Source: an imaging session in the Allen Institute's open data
# Inhibition in the visual cortex of a mouse that must brake before it can answer

This mouse had learned to lick for water when a picture changed, yet on this day it caught only 27% of the changes. The inhibitory neurons of its primary visual cortex signalled the changes perfectly well, including those it missed. Early on it seldom answered them. Later, much of the trouble lay in its legs. It ran at a median of 42 cm/s and almost never licked without stopping first, and braking took long enough that the lick often came late.

The habit supplied hundreds of abrupt stops, and these expose how the inhibitory network is run. Running holds nearly the whole network at a raised level, and each stop lets that level fall within half a second. On top of this shared drive, the cells differ by depth. Those near the surface tend to be active between pictures, wax and wane over minutes, and stay subdued after a reward. The deeper ones follow the pictures and the running, and otherwise hold steadier.

## The cells and the task

Cortical inhibition comes from several families of interneurons. From other work, parvalbumin (PV) cells inhibit the bodies of excitatory neurons, and somatostatin (SST) cells inhibit their dendrites. VIP cells mainly inhibit other interneurons, and neurogliaform cells spread slow inhibition near the surface. In this four-month-old male, the calcium indicator jGCaMP8s was targeted to all inhibitory neurons at once. The recording therefore samples the families together, and any family name attached to a cell below is a guess.

The sample is 558 cell bodies in a column 400 µm wide, imaged about 11 times a second at eight nominal depths from 36 to 300 µm. That spans roughly layer 1 to the bottom of layer 2/3. I call the 290 cells at 36–150 µm "upper" and the 268 at 190–300 µm "deep". Activity is given as percent change in fluorescence from each cell's baseline (ΔF/F). Baseline is a low level of activity and need not mean silence.

The mouse was head-fixed and free to run on a disc. For an hour, one of eight familiar photographs flashed for 250 ms every 750 ms, with grey in between. After ten or more repeats the photograph changed, and a lick within 750 ms earned water. Premature licks postponed the change. The session belongs to the last stage of training, in the variant labelled "lapsed". No flashes were omitted and no images were new. Five minutes of grey screen came before and after the task, and a short film ended the session. Activity rose about 50 ms after each logged flash, as a visual response should.

## 1. Many misses were detections that came too late

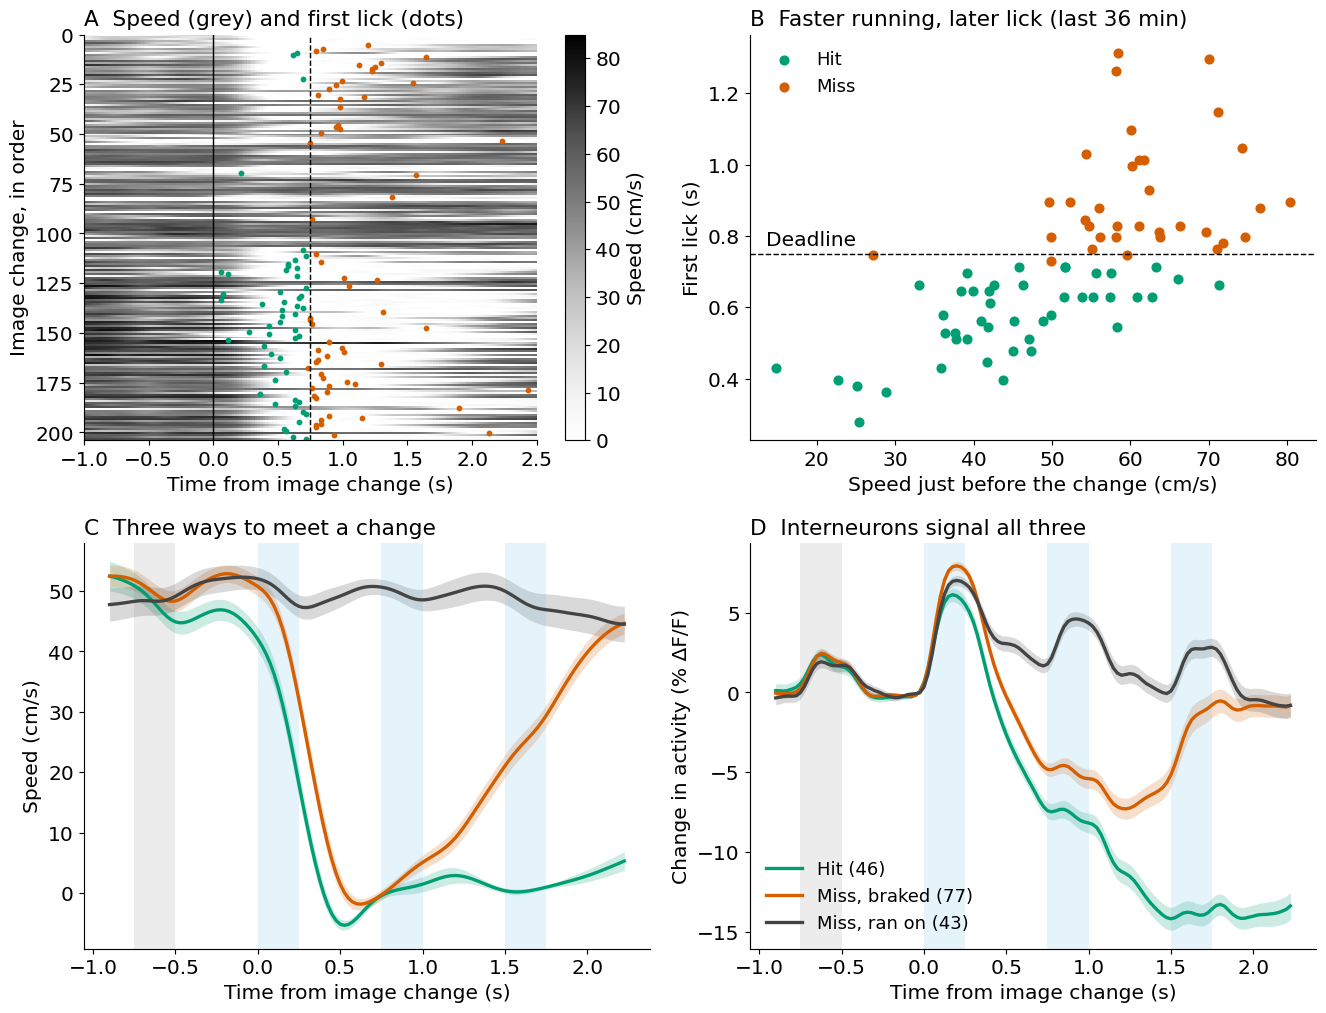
*A, B: running and licking at image changes; green dots are hits and orange dots misses. C, D: speed and mean interneuron activity for changes met while running. Blue bands mark flashes of the new image.*

The mouse hit 53 of 199 changes. It started badly and then improved, with 4 hits out of 103 in the first 24 minutes and 49 out of 96 afterwards. It was also impulsive, ending 505 of 739 trials with a premature lick.

Its running shows that it noticed more than it scored. On 77 of the 130 misses that it met at a run (59%), it lost at least half its speed within 0.7 s. It did so on only 8% of repeated flashes that likewise drew no prompt lick. Even on misses with no lick at all in the next three seconds, it braked on 31%, against 6% for repeats. Slowing began about 0.2 s after the change.

Stopping was all but a precondition for licking: 98% of lick bouts began below 10 cm/s. On 75 of the 77 braked misses the mouse was that slow before the deadline, typically by 0.4 s, but a lick needed a few tenths of a second more. In the last 36 minutes, each extra 10 cm/s at the moment of change delayed the lick by about 0.1 s (rank correlation 0.71, 78 trials). The mouse then hit 83% of changes that it met at 15–50 cm/s, and 26% of those it met at higher speed. Of its 47 misses in that period, 34 were followed by a lick within 1.5 s of the change, against a third of comparable repeats.

Some slow approaches were probably guesses, with braking already under way. Without those trials the correlation weakens to 0.51 but remains. Momentum also cannot explain the first 24 minutes, which held two thirds of the misses. There the mouse hit only 3 of 47 changes met at 15–50 cm/s, and for a stretch it ran through most changes. That looks like a real loss of interest.

## 2. The interneurons report a change whether or not the mouse acts

A repeated flash raised mean activity by 2.0% ΔF/F, and a changed image raised it by 6.5%. Of the 558 cells, 235 responded significantly more to the change, and 2 responded less. The enhancement lasted essentially one flash. When the mouse kept running, the second flash of the new image gave only 2.5%.

The signal hardly depended on the outcome. It was 5.6% on hits, 7.2% on misses with braking, and 6.4% when the mouse ran straight on. The smaller value on hits may reflect the slowing that often preceded them. Within about the first 0.2 s, the population distinguished a single change from the preceding repeat almost perfectly in all three cases. On held-out trials it scored 0.96 to 0.98, where 0.5 is chance and 1 is perfect.

Any link to behaviour was faint. Among misses, larger responses went with harder braking once image and prior speed were allowed for (correlation 0.20), but this faded to about 0.1 or less when hits were included. History mattered a little: the longer the old image had been repeated, the larger the response to its replacement (correlation 0.26 among misses).

The probable mechanism is adaptation. Repetition weakens the excitatory inputs carrying one image, and a new image recruits rested inputs. Interneurons that pool many inputs would then give a general change signal without computing any comparison. Because that signal survives on ignored trials, the decision to act was probably lost somewhere beyond this circuit.

## 3. Two groups take turns, and the surface favours the gaps

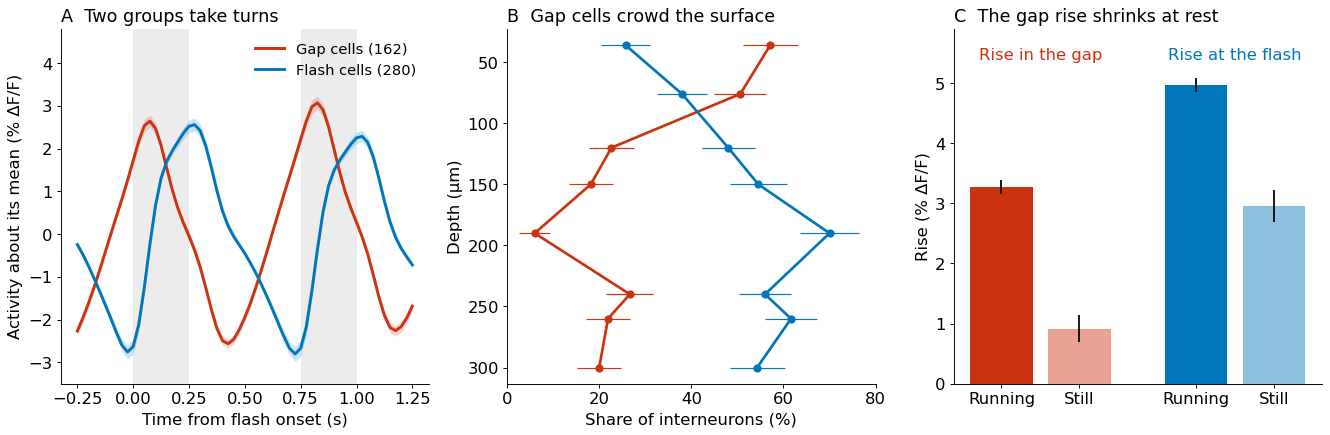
*A: mean activity over two flashes (grey bands). B: share of each group at each depth. C: size of each group's rise during running and standing.*

Half the interneurons (280) rose when an image appeared and peaked near its end. I call these flash cells. Another 162 (29%, or nearer 40% by a looser criterion) climbed during the last 300 ms of grey, peaked just after the next image arrived, and then fell while it was still on the screen. I call these gap cells. The size of a cell's climb was highly repeatable between separate sets of trials (correlation 0.97). It was absent from the surrounding mesh of processes, the neuropil. The two groups are best seen as ends of a range of timings.

Gap cells made up 54% of interneurons in the top two planes. Their share fell to 6% at 190 µm and recovered to 23% at 240–300 µm. Flash cells showed roughly the opposite profile, from 26% at the top to 70% at 190 µm.

The climb depended strongly on the animal's state. It measured 3.3% ΔF/F during running and 0.9% during standing, a loss of nearly three quarters. The flash cells' response fell less, from 5.0% to 3.0%. Most standing involved licking, so stillness and licking are hard to separate here.

VIP cells in this task are known to ramp between familiar images and to be suppressed when the images appear (Garrett et al., 2020, eLife). Many gap cells are probably VIP cells, though their abundance at the very top suggests that layer 1 types join in.

The ramp looks like anticipation, but release from inhibition would produce it too. On the long grey screen after the task, gap cells settled at 26% ΔF/F during running, up from 16% in the task's last five minutes and about as high as early in the task. Flash cells dropped from 12% to 6%. Gap cells thus need no rhythm to be active. My guess is that running supplies a steady drive, which the flash cells interrupt each time an image appears.

## 4. Each stop withdraws inhibitory activity across the column

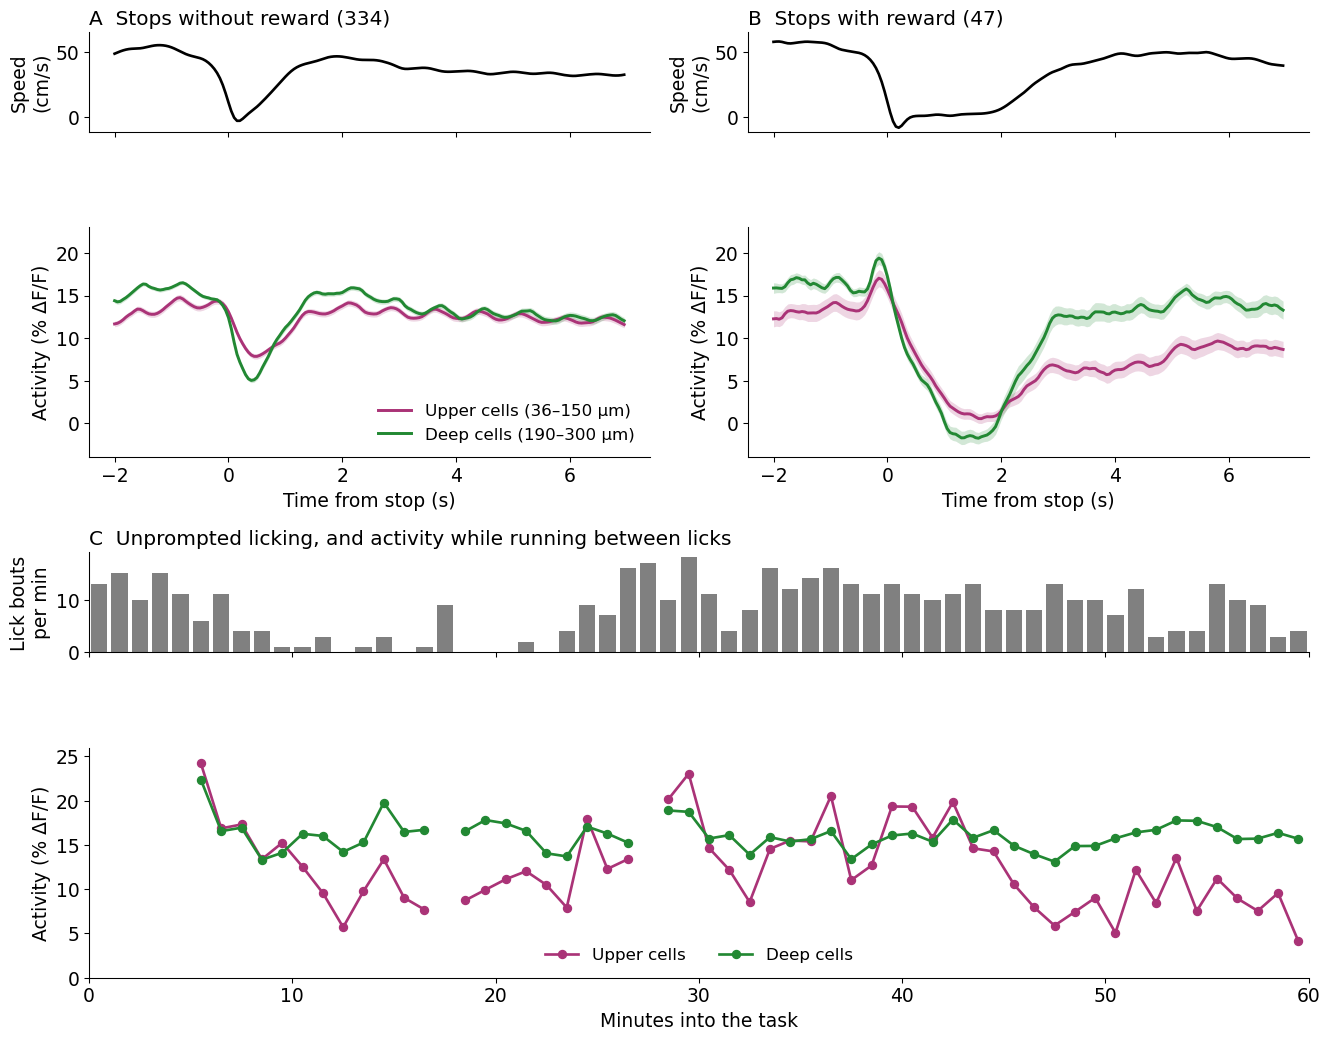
*A, B: speed and activity around abrupt stops. C: lick bouts not prompted by a change, and activity during lick-free running, adjusted for image and speed. Breaks are minutes with too little steady running.*

The mouse made 334 abrupt stops away from any image change. Mean activity fell from 14.8% to 7.3% ΔF/F, trailing the fall in speed by about 0.2 s. It recovered as running resumed. The drop was significant in 455 cells (82%), whereas randomly shifted stop times flagged at most 8. Gap cells and flash cells fell by similar amounts, but deep cells fell further than upper ones, by about 9 points against 6.

Licking was not required, since 41 stops without a lick still lowered activity by 4.7 points. Nor were images required: stops on the grey screen lowered it by 4.1 points. There the groups parted, with gap cells losing 6.9 points and flash cells only 2.1. In other work, running activates VIP, SST and PV cells alike, on grey as well as with patterns (Pakan et al., 2016, eLife), so this split does not identify the families. My guess is that running drives gap cells fairly directly, perhaps through acetylcholine, and amplifies the visual input to flash cells.

Braking also appears to jolt the brain. The focal plane drifted by 4–9 µm over the session, and cells that brightened with this drift dimmed least at stops (correlation 0.60). Of 37 cells that seemed to be excited by stopping, 35 were of this kind, so I do not trust them as a class of stop cells. Movement does not explain the common drop, however. The 137 cells whose brightness was indifferent to the drift fell by 7.6 points, the same as the whole population.

One consequence is that the large difference between hits and ignored changes a second after the change is probably mostly a difference in running.

## 5. Upper cells carry a slow state that deep cells largely ignore

Rewarded stops lasted about 2.5 s and took mean activity all the way down to baseline. During drinking, 459 cells were significantly below their running level and 5 were above it. This is unexpected, because reward activates most VIP cells across the cortex in mice learning an auditory task (Szadai et al., 2022, eLife). Here any such activation was absent, or was swamped by the loss of running drive.

The two depths then recovered differently. Between 1.5 and about 4 s after running resumed, the mouse had regained most of its speed (48 against 55 cm/s). Deep cells were most of the way back too, at 13.9% ΔF/F against 16.4% before the stop. Upper cells were still down by a third, at 8.6% against 12.9%. The new image and the braking do not account for this. About six seconds after a change, upper cells were down 4.7 points on hits, but only 1.5 on 53 misses where the mouse stopped and licked too late for water. Long unrewarded pauses were too few and variable to separate the water cleanly from the longer rest.

The same division appeared over minutes. During lick-free running, with image and speed allowed for, upper cells varied almost three times as much from minute to minute as deep cells. Upper gap cells swung most, typically by 7 points, against 3 for upper flash cells and 2 for deep gap cells. The upper cells' level followed how often the mouse tried its luck with unprompted licks (correlation 0.44 over 53 minutes, higher than for any of 46 time-shifted comparisons). They averaged 10.2% in minutes with two or fewer such bouts and 14.6% in minutes with ten or more. Deep cells stayed at 16% in both (correlation −0.05). The gap cells' climb grew in eager minutes as well, from 2.7% to 3.9%.

The link to licking is the least secure finding. Because premature licks postponed changes, eager minutes were also minutes of long repetition, and allowing for this weakened the link to about 0.3, at the edge of chance. It was 0.35 in the upper cells least affected by drift. Uncorrected deep fluorescence showed some of the link once its slow trend was removed. Upper activity was low in the final quarter hour although the mouse kept earning water. Within a given minute, it said almost nothing about which flash would provoke a stop.

Layer 1 receives dense long-range and neuromodulatory input, and interneuron subtypes are known to differ systematically in how they follow brain state (Bugeon et al., 2022, Nature). My guess is that the upper cells reflect an arousal or wanting that running speed does not capture, and that a drop of water briefly relieves it.

## 6. Nearly every cell carries the image, and the trace outlasts it

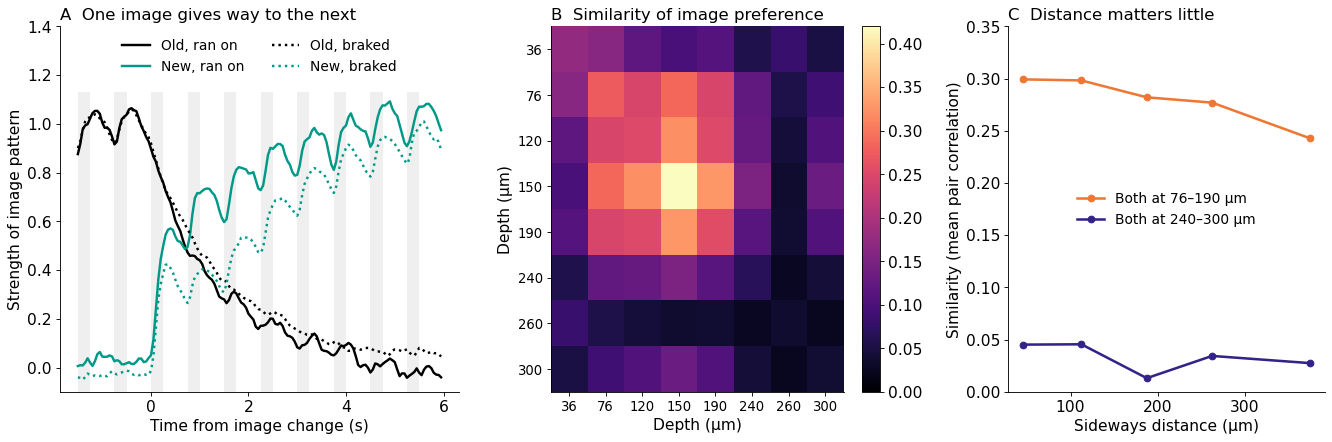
*A: strength of the population patterns for the old and new image, with 1 as the level before the change. B, C: correlation between two cells' preferences among the eight images, by depth and by sideways distance.*

These interneurons were the opposite of sparse. Their traces wandered continuously instead of showing isolated bursts. Median skewness, a measure of how much rare large events dominate, was only 0.37, and just three cells exceeded 2. Tuning was broad, with a median sparseness of 0.22 on a scale where 0 means equal activity for all images and 1 means activity for only one.

Broad tuning was nevertheless reliable. The level of activity depended on the image in 520 cells (93%), including 88% of gap cells. In the median cell, the best and worst images differed by 13% ΔF/F, three times the ripple of the average flash cycle. Each photograph therefore set up its own standing pattern across the network. After a few repeats, a single snapshot at the end of the grey gap identified the preceding image on 99.5% of held-out flashes. Chance is 12.5%, and running speed alone gave 13%.

After a change, the old pattern faded to half in about 0.9 s. It faded faster at 240–300 µm (0.55 s) than at 76–190 µm (1.2 s). When the mouse kept running, the new pattern needed about five flashes to reach 90% of full strength.

It is tempting to call this the memory that the task requires, but one observation argues against it. Braking stalled the growth of the new pattern, which reached 0.36 on the second flash instead of 0.67. It did not hasten the loss of the old one, which stood at 0.46 instead of 0.39. A pattern maintained by ongoing firing should have suffered when the network lost its drive. Leftover calcium would behave just as observed, so much of the persistence probably reflects slow clearance from the cell bodies.

## 7. One band of depth shares its image preferences

Cells at 76–190 µm tended to like the same photographs. Two of the eight images were the favourites of 61% of them, where an even split would give 25%. The preferences of two such cells in different planes correlated at 0.28 on average. At 240–300 µm the figure was only 0.03. This was not because deep tuning was noisy, since individual cells repeated their own preferences equally well in both bands (0.88 and 0.89).

As a result, summed activity in the shallower band varied more than twofold between images, from 6.9% to 15.3% ΔF/F. In the deeper band, individual preferences largely cancelled, and six of the eight images gave nearly the same total, 16–17%.

Sideways distance mattered much less than depth. Within the shallower band, similarity slipped only from 0.30 for cells less than 75 µm apart to 0.24 beyond 300 µm. Shared flash-to-flash fluctuations behaved alike. They were stronger among upper cells than deep ones (0.15 against 0.06), and across all depths fell only from 0.10 to 0.08 with distance.

Stray light from the neuropil is an unlikely cause. The neuropil was equally uniform in both bands, and subtracting it in full left the contrast intact (0.21 against 0.01). No cell appeared to be counted in two planes. The film gave the same ordering (0.31 against 0.15). One result goes the other way: the quick rise at each flash was more alike among the deeper cells (0.26 against 0.17). The agreement in the shallower band thus concerns its sustained activity.

A plausible explanation is that the shallower interneurons sample a common, widely spread excitatory input, while the deeper ones draw on more individual sets of partners. A different mixture of families at each depth could do the same.

## What this adds up to

In this one mouse, on one day, the interneurons combined three signals on different time scales. A brief visual signal marked every kind of change, whether or not it was acted on. A running signal came and went within a second and reached nearly all cells. A slower signal, lower after reward and loosely tied to eagerness, was strongest in the gap cells of the top 150 µm.

Excitatory cells and the pupil were not measured. Since some interneurons inhibit other interneurons, the net effect on cortical output remains open. The clearest prediction is that molecular identification would show the gap cells to be mainly VIP and layer 1 types, and the flash cells mainly PV and SST types.

